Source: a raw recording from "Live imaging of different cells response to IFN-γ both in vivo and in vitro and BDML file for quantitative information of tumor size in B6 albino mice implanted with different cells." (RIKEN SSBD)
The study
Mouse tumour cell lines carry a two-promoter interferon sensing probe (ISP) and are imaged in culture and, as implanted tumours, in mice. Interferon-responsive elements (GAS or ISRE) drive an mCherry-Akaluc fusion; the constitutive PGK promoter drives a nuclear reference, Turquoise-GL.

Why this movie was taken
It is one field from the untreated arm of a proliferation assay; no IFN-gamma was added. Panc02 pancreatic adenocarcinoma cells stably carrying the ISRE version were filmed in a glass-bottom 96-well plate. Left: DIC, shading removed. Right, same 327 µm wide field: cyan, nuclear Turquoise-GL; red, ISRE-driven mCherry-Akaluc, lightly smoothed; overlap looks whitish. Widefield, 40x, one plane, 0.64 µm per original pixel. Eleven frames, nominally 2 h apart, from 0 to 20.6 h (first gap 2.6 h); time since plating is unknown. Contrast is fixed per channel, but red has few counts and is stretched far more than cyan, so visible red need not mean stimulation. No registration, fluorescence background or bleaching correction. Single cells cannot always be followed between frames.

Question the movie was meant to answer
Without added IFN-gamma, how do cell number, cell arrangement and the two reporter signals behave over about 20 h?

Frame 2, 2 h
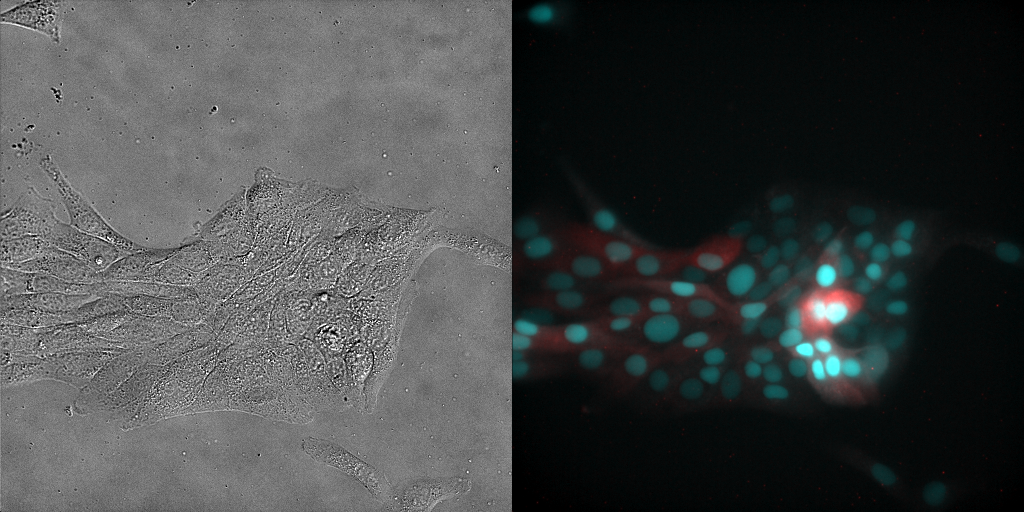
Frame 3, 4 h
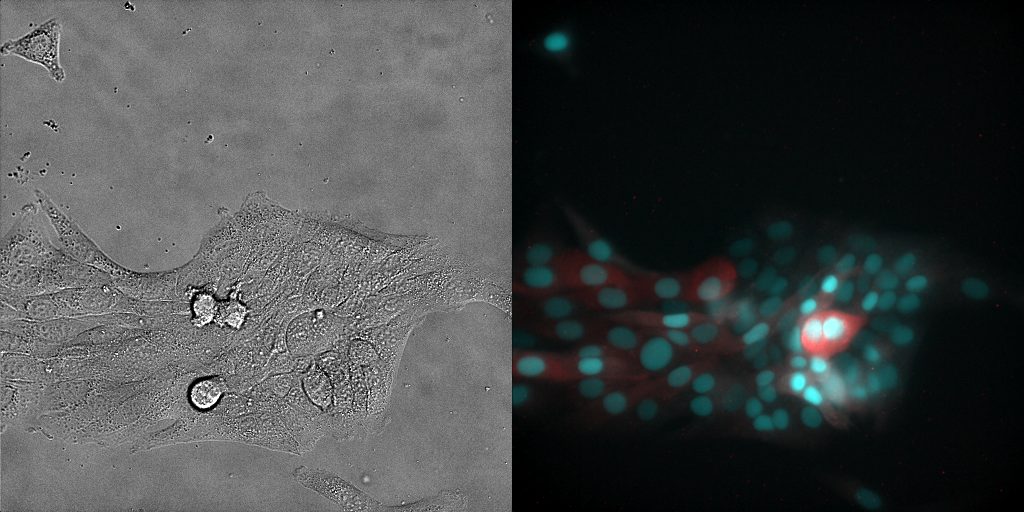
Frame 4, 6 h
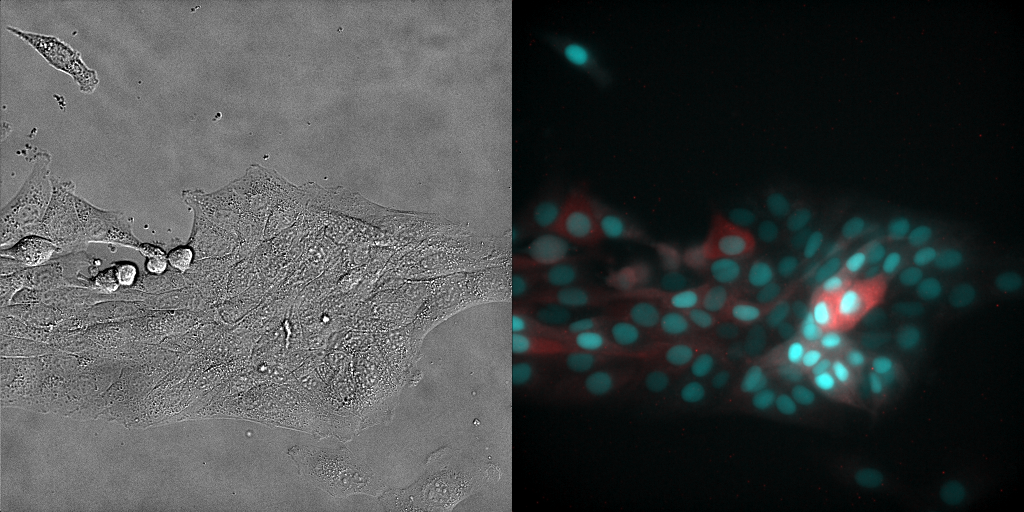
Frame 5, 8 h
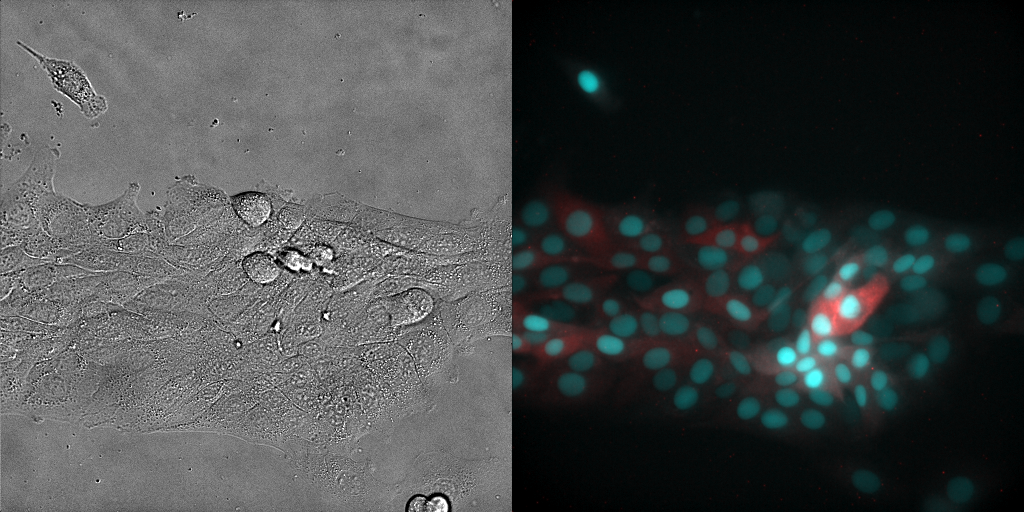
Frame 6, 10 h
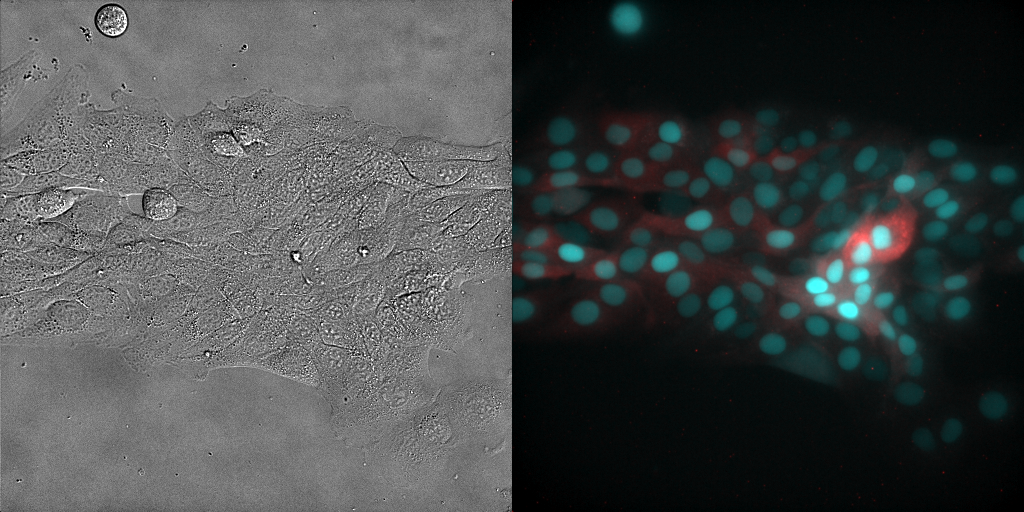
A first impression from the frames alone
The strongest ISRE-reporter cell or sister pair shows no division for about 18 h while its nuclei enlarge and neighbours keep dividing. Seen: two nuclei appear together at 2 h where a rounded cell with diffuse Turquoise-GL lay at 0 h. The same number, two, is present in every later frame, and both look larger at 16-21 h than at 2-6 h. Over the same period the adjacent bright cluster gains several nuclei. Known: interferon-type signalling can slow proliferation, and tetraploid, DNA-damaged or senescent cells can switch on ISRE genes through cGAS-STING. Inference: high reporter output and cell-cycle delay may be linked here, in either direction. A long-lived cell could also simply accumulate stable mCherry without diluting it. The notes debate binucleation but not this lack of division.

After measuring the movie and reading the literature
One bright reporter pair pauses; bright cells elsewhere divide
One pair of very bright reporter nuclei stays undivided for at least 18 hours and gains no nuclear reference reporter, so it may be a slow or paused pair, but bright cells in another field divide, so a link to interferon signalling is untested.

First, what was not done and what went against me. There is no cycle-length distribution for untreated Panc02, no DNA-content, damage or endogenous ISG readout, and only one pair. A comparison of mitoses in mCherry-high and -low cells was attempted and failed. My first reading, an ordinary interphase, predicted rising nuclear reporter; measurement showed otherwise.

Seen: in 1 of 1 pair, two nuclei stay in the strongest mCherry region in 10 of 10 frames, 2.6-20.6 h, with no rounding. At 0 h the red signal lies over a rounded DIC doublet with diffuse Turquoise, so the clock probably starts at a division. Whether it made two cells or one binucleate cell is unresolved: DIC favours two, but the red profile shows no dip between the nuclei.

The nuclei spread by about 1.4- and 1.5-fold, yet their integrated Turquoise is flat or slightly lower. Clipping affects the early frames, so it cannot hide a doubling. In the same field, the bright cluster below goes from 6 to 11 nuclei and from 286 to 500k Turquoise, though influx may contribute. In s63 the same measurement sees what a cycling cell does: one bright daughter rises from 59 to 108k and from 352 to 497 px in 8 h, then is followed by two small nuclei. The pair thus looks slow or paused (about 55%), with a film too short for an ordinary cycle as the main rival (about 40%). HeLa interphase is about 20 h.

Untested: the cause. Against a general link to ISRE output, 2 of 2 of the brightest s63 mothers round up and yield two red nuclei, with Turquoise conserved (125 to 59 + 65k; 115 to 66 + 58k), and 1 of their 4 daughters probably divides again 8-12 h after birth; the other three have no known outcome. Those cells are less extreme relative to their field than this pair, so they narrow the claim rather than refute it here. Mean red does not rise, while summed red rises about 1.3-fold from frame 2; undiluted mCherry is enough for that.

Data limits: one widefield plane, 2 h gaps, field shifts, smoothed red, fixed stretch and clipped Turquoise could distort area and early intensity. Shared fading is modest: the field's 90th percentile falls from 46 to 39k. None of these would hide a division, which should halve area and Turquoise.

The likely source paper reports that IFN-gamma slows Panc02 as a population, not this. What is left as new is a single untreated pair: worth a lineage survey, not a claim.

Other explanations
1. Ordinary-length interphase, film too short: about 40%. For: untreated HeLa interphase median 20.4 h (PMC3180452). Against: flat Turquoise; a probable s63 cycle of 8-12 h.
2. ISRE or interferon-type activity causing the delay, or sharing its cause: about 6%, inside the 55%. For: the pair is a stronger outlier in its field (ring red 169-212, median about 30) than the s63 cells (about 200, median 64), so they are not an equal-brightness test, and brightness is not comparable between movies. Against: mCherry-high cells divide; the pair's mother was already red when it divided; red per pixel does not rise.
3. DNA damage, senescence or cGAS-STING: about 2%. No giant nucleus or visible micronucleus; no readout.
4. Failed cytokinesis, one binucleate cell (a separate question from timing): about 20%. I earlier said 4%. The red profile between nuclei shows a ridge, not a dip, so mCherry does not prove a boundary; the DIC cleft at 0 h and a DIC line at 18.6 h favour two cells.
5. Missed division with a daughter leaving: about 1%. It should halve nuclear area and Turquoise, as in s63; no such step.
6. Bleaching or lamp drift: unlikely alone, about 3%. Main-field median per nucleus is 15.5 to 15.0k over frames 2-11 but the 90th percentile falls 46 to 39k, so some decline is shared.

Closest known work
Nearest opened: PMC10511040 (opened in part). Same probe, cell line and assay; IFN-gamma slows Panc02 as a population. Differs: IFN-gamma added, no single-cell fate. Left as new: one untreated bright pair that neither divides nor gains nuclear Turquoise in 18 h.
PMC3180452 (opened in part): nuclear area and intensity tracked from mitosis to mitosis; untreated HeLa interphase median 20.4 h. Differs in cell line, H2B marker and frame rate.
PMC10837050 and PMC7210884 (not opened; search abstracts only): micronuclei and cGAS-STING, cGAS-STING and p21. They bear only on rival 3.

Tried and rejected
First version of this report: ordinary interphase at 88%, withdrawn after checks. Also withdrawn: 'equally bright cells', and the mCherry boundary as evidence for two cells. Nuclear counts as a doubling time: cells spread and the field shifts. Fixed-radius cluster count: flat at 10-13, goes against neighbour expansion, but the pair moves and the circle cuts the cluster. Automatic DIC-rounding detector to compare mitoses in mCherry-high and -low cells: failed, it flagged flat areas, missed the 0 h doublet, and output was cut after s63 frame 1. Other s63 daughters could not be followed in crowding. s62 red island, four to five bright nuclei: only suggestive. s62 left edge: no usable lineage. No Panc02 doubling time found in returned abstracts.

